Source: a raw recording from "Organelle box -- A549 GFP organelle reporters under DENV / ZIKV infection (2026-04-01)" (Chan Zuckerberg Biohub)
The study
Live A549 human lung adenocarcinoma cells, each well carrying one GFP-tagged organelle marker, were filmed in 3D on a spinning-disk confocal, either uninfected or after adding Dengue or Zika virus, with two replicate wells per condition for each marker. With this marker there are 16 uninfected, 17 Dengue and 17 Zika fields.

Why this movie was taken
It is one field of the uninfected control, well C2, one of many collected as a comparison for infected wells; it was not chosen for what it shows. Left: GFP-tagged EEA1, an early endosome marker, as a maximum projection that may not span the cells' whole depth, with gamma 0.7 and fixed contrast; the brightest parts can saturate. Right: label-free phase, one plane. Scale 0.352 µm per pixel. Only 4 frames, at 0, 6, 12 and 18 h after the first frame; in infected wells filming began a few hours after virus was added. Cells can move, divide or detach unseen between frames. Bleaching, drift and focus are not corrected. Predicted nucleus and membrane channels are not shown.

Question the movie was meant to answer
Without virus, what do the EEA1 signal and the cells look like over 18 h, and does either change?

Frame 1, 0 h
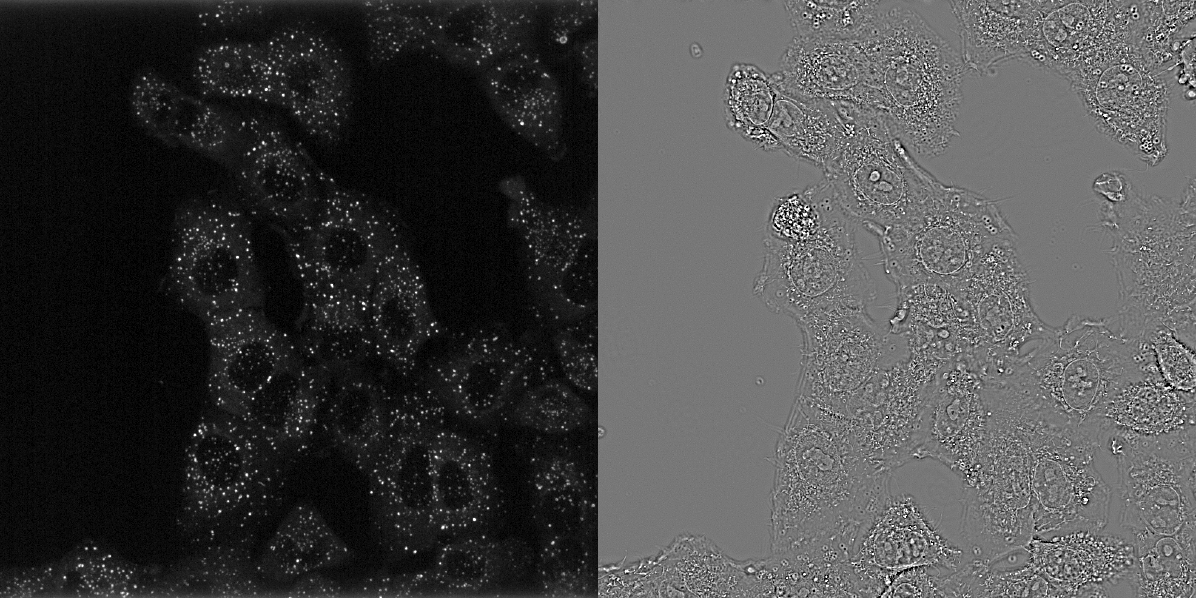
These A549 cells are epithelial-like lung tumour cells that constantly take in membrane and fluid, and GFP-EEA1 marks the early endosomes where that cargo is first sorted. From other work, EEA1 is recruited from the cytosol by active Rab5 and the lipid PI3P (PMC12162657). It then tethers incoming vesicles and early endosomes so they can fuse, before cargo is recycled to the surface or sent on toward lysosomes. In other cell lines, Dengue and Zika viruses enter by endocytosis and pass through Rab5-positive early endosomes (PMC2592694, PMC7069030), so these uninfected cells show how far the compartment varies without virus.

At the start, the early endosomes are numerous and separate, appearing as small puncta through the cytoplasm of nearly every cell, roughly 50 detectable per nucleus. They are already about one and a half times denser beside the nucleus than the field average, but none of the cells has gathered them into one large cluster. One cell holds a single EEA1-lined ring about 2.5 µm across, a rare swollen endosome or macropinosome. The fainter haze between puncta is probably EEA1 not bound to endosomes. Nuclei exclude most of the signal, and the few puncta over them probably lie above or below, flattened into view by the projection.

In phase, most cells are flat and attached, with clear nuclei, nucleoli and granular cytoplasm. They form a connected but incomplete sheet covering about two thirds of the field, leaving open space to move or divide into. One compact, granular, rounded body beside the left-hand cells could be a rounded or dying cell.

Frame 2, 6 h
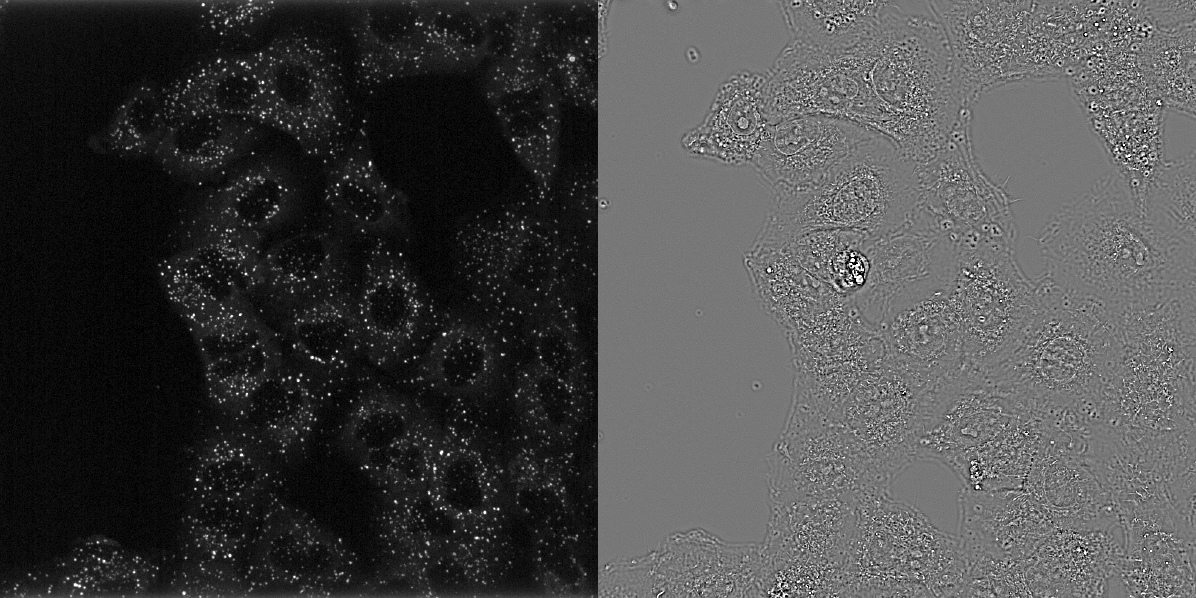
The cells are spreading and rearranging to fill the free space in the sheet, now covering about 72% of the field. The slit among the central cells is filled by a thin cell with its own nucleus, so a whole cell has moved in rather than only a margin. A broad, thin cell occupies much of the lower part of the opening on the right, and the cell at the upper-left edge has pushed a pointed protrusion outward. This probably reflects ordinary crawling and flattening. At the left edge, two closely apposed pairs of flattened nuclei now sit near where single rounder nuclei lay at 0 h. They look like sister nuclei, so one or two divisions probably happened between frames, though no mitotic figure was caught and cells cannot be matched with certainty over six hours.

EEA1 still marks many separate small endosomes, about as many per nucleus as before, so the compartment has kept its general form. Several central cells have a clearer ring of puncta around the nucleus, with little signal in their thin margins; this sharpens a perinuclear excess already present at 0 h. Endosomes may have moved inward along microtubules, but flattening could also leave most of them in the thicker perinuclear cytoplasm. The haze over the cells as a whole has not dimmed, so its weakness in some cells fits thinning better than bleaching.

A compact, highly refractile body now lies against or over a left-central cell. If it is the earlier granular body, its condensed look favours a dying cell or its remnant. Another refractile, granular cluster is just coming into view among the cells at the lower edge.

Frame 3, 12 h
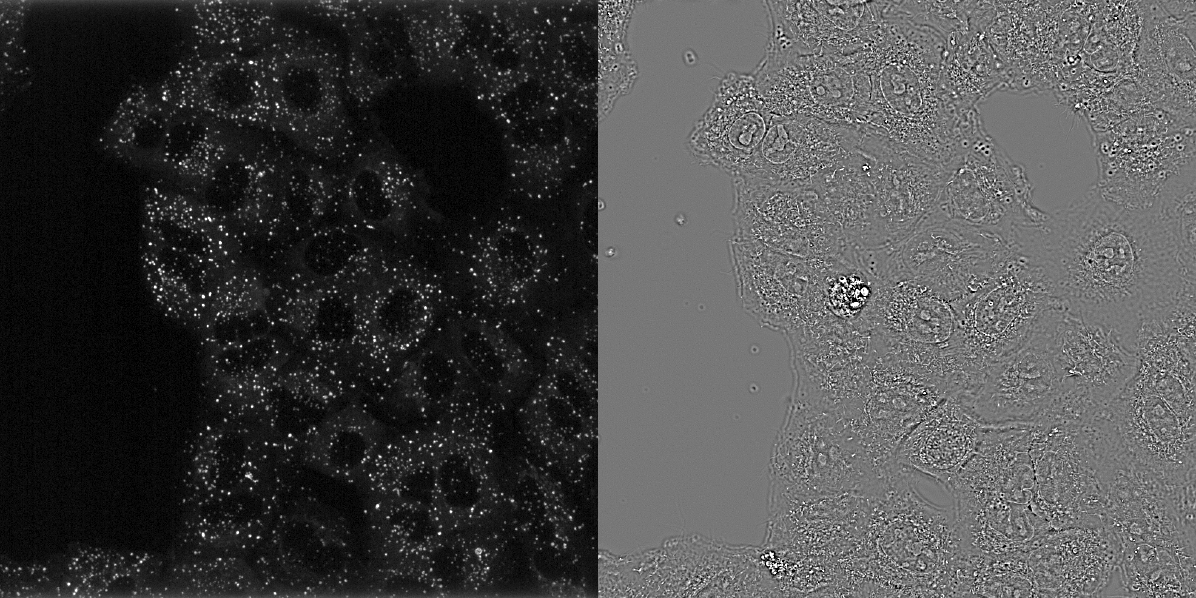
The cells keep migrating and spreading, and the sheet is denser and more continuous. The small lower gap has narrowed to a slit, and the large opening on the right is roughly 40% smaller. Cells along the upper half of the left free edge have advanced 10 to 15 µm behind broad margins, while the edge below them has hardly moved, and a new cell has entered the large gap from the upper-left corner. The upper-left cell has lost its pointed protrusion, as crawling cells do when they extend and retract. The paired nuclei at the left edge persist side by side, as expected of daughters that stayed together. More nuclei are packed into the centre, from cells moving in, unseen divisions or both; no mitotic figure is visible.

The early endosomes remain separate puncta without widespread enlargement or collapse beside the nucleus. They are more crowded per area of sheet, yet their number per nucleus is about the same, so the sheet seems to be gaining cells rather than each cell gaining endosomes. Perinuclear rings persist in some central cells, but elsewhere puncta are scattered or gathered to one side. That argues against a steady inward shift and suggests their arrangement follows cell shape and microtubule transport. One lower cell holds a single EEA1-lined ring about 2.5 µm across, so an occasional swollen early endosome or macropinosome occurs without virus.

The refractile body remains near the left-central cells, rounder. The small puncta seen there probably belong to the cell beneath, while a dim, smooth, round spot at its rim does not look endosomal. This fits dying-cell debris, though phase alone cannot confirm death. A second refractile cluster now lies near the lower-left corner of the sheet.

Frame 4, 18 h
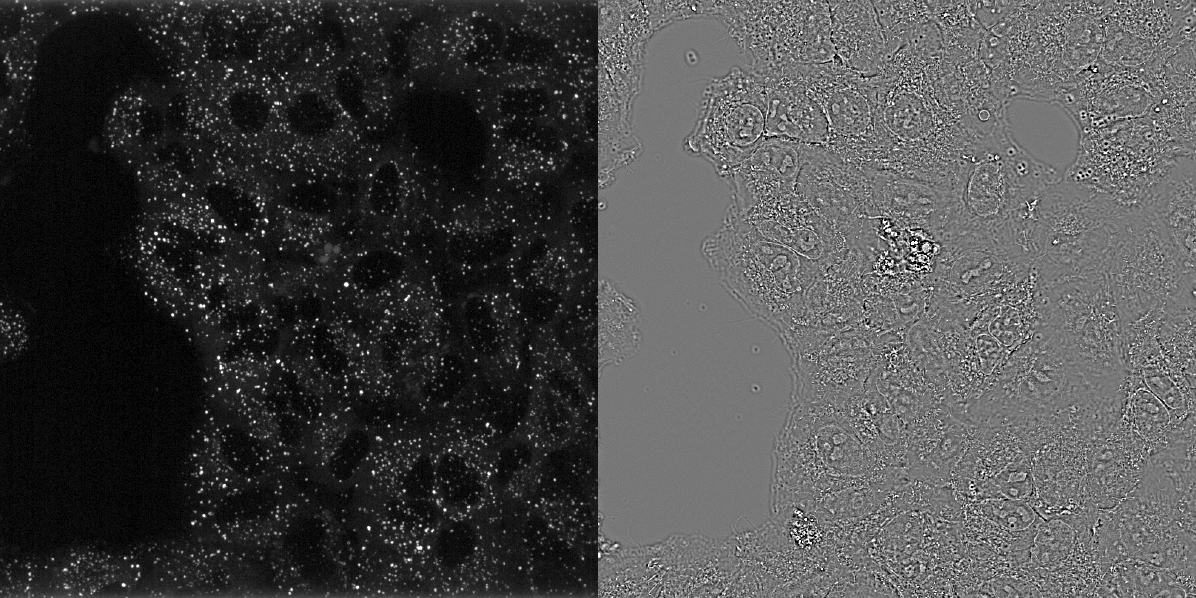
The cells have closed more of the free space and now cover about 84% of the field: the lower slit is gone, the right-hand opening has shrunk to a small oval, and cells from the far left and top edges have advanced into the large gap. Nuclei are more crowded, close to 50 against about 26 at the start, a larger rise than the extra covered area alone would give. Crawling and spreading therefore probably combined with divisions that fell between frames; several nuclei sit in close pairs, though no mitotic figure is visible.

The early endosomes are still abundant, separate puncta, with no general swelling or clustering. Per area of sheet they are roughly 30% denser than at 0 h, but per nucleus there are still about 50, so the increase probably comes from packing more, narrower cells together, not from a larger compartment in each cell. The perinuclear excess present in every earlier frame is weakest now and puncta are more evenly spread, as expected when cells lose their thin margins; this again ties the ring pattern to cell shape. Over 18 h, the cells rearrange much more than the EEA1 compartment does.

The left-central refractile body seems to have loosened into an irregular cluster some 25 µm deeper in the sheet, if it is the same body. A few dim, smooth round bodies in the EEA1 channel overlap it, brighter than the one on the body at 12 h and unlike endosomal puncta. This fits a dead cell breaking up, with leftover GFP or autofluorescence. Epithelial cells can engulf apoptotic cells (PMC7448217), but uptake is not shown here. The second refractile cluster persists near the lower-left corner.

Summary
A549 cells continually internalise membrane and fluid. From other work, EEA1 binds Rab5- and PI3P-positive early endosomes (PMC12162657) and tethers vesicles for fusion before cargo is recycled or degraded. At 0 h, GFP-EEA1 marks many separate puncta through the cytoplasm, somewhat denser beside the nuclei and largely excluded from them, while the cells form an incomplete sheet covering about 66% of the field. By 6 h a nucleated cell has filled the central slit, others have extended broad, thin margins, and some central cells have clearer perinuclear rings of puncta. At 12 h the lower gap is a slit; by 18 h it is closed, the right-hand opening is a small oval and cover is about 84%. Nuclei rise from about 26 to nearly 50, with sister-like pairs at the left edge from 6 h, so divisions probably added to cells moving in, although no mitotic figure was caught here. The perinuclear excess is weakest at 18 h, when cells are most crowded, which fits dependence on cell shape. A granular body seen at 0 h may be the refractile body at 6 and 12 h, which at 18 h looks like fragmented dead-cell debris.

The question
Without virus, EEA1 stays as abundant, separate puncta in all four frames, with no general enlargement or collapse into one perinuclear cluster. Isolated rings about 2 to 2.5 µm across, swollen endosomes or macropinosomes, appear at 0, 6 and 12 h, so a rare one is not a sign of infection. Puncta per area of sheet rise by about 30%, but puncta per nucleus stay near 50, and typical brightness does not fall, so bleaching is not evident. Three other uninfected fields also fill in and end with denser puncta. The cells change more, filling the sheet and becoming crowded by 18 h, while most look healthy. The movie answers the question partly. It shows the general pattern clearly, but one field at six-hour intervals cannot measure endosome traffic or count divisions, and focus and cell thickness affect brightness. Infected wells should therefore be compared at matched times and cell densities, per cell as well as per area.

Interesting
1. The enclosed gaps close while the lower part of the long left edge advances hardly at all; the cells above it push outward by about 20 µm over 18 h. In other epithelia, cells close gaps by crawling and by an actin cable, and concave edges advance faster (PMC4510701). Here the bulging stretch leads, which favours crawling there. The difference is clear, the mechanism unknown. Frequent imaging with an actin reporter and myosin inhibition would test it.

2. The cells along the advancing upper half of the left edge carry dense, bright puncta at 12 and 18 h, about 95 per 1000 µm² against about 60 in the interior. Edge cells might take up or recycle more membrane, but their haze is also brighter, so thickness or reporter level could explain it. Confidence in the difference is moderate, in the cause low. Per-cell 3D counts normalised to total GFP, plus transferrin uptake, would test it.

3. A second refractile, granular cluster enters at the lower edge by 6 h and lies near the lower-left corner of the sheet at 12 and 18 h. It may be another dead cell, so some background death probably occurs without virus. Confidence is moderate. A death dye and caspase reporter would test this, and a membrane marker could show uptake by neighbours.

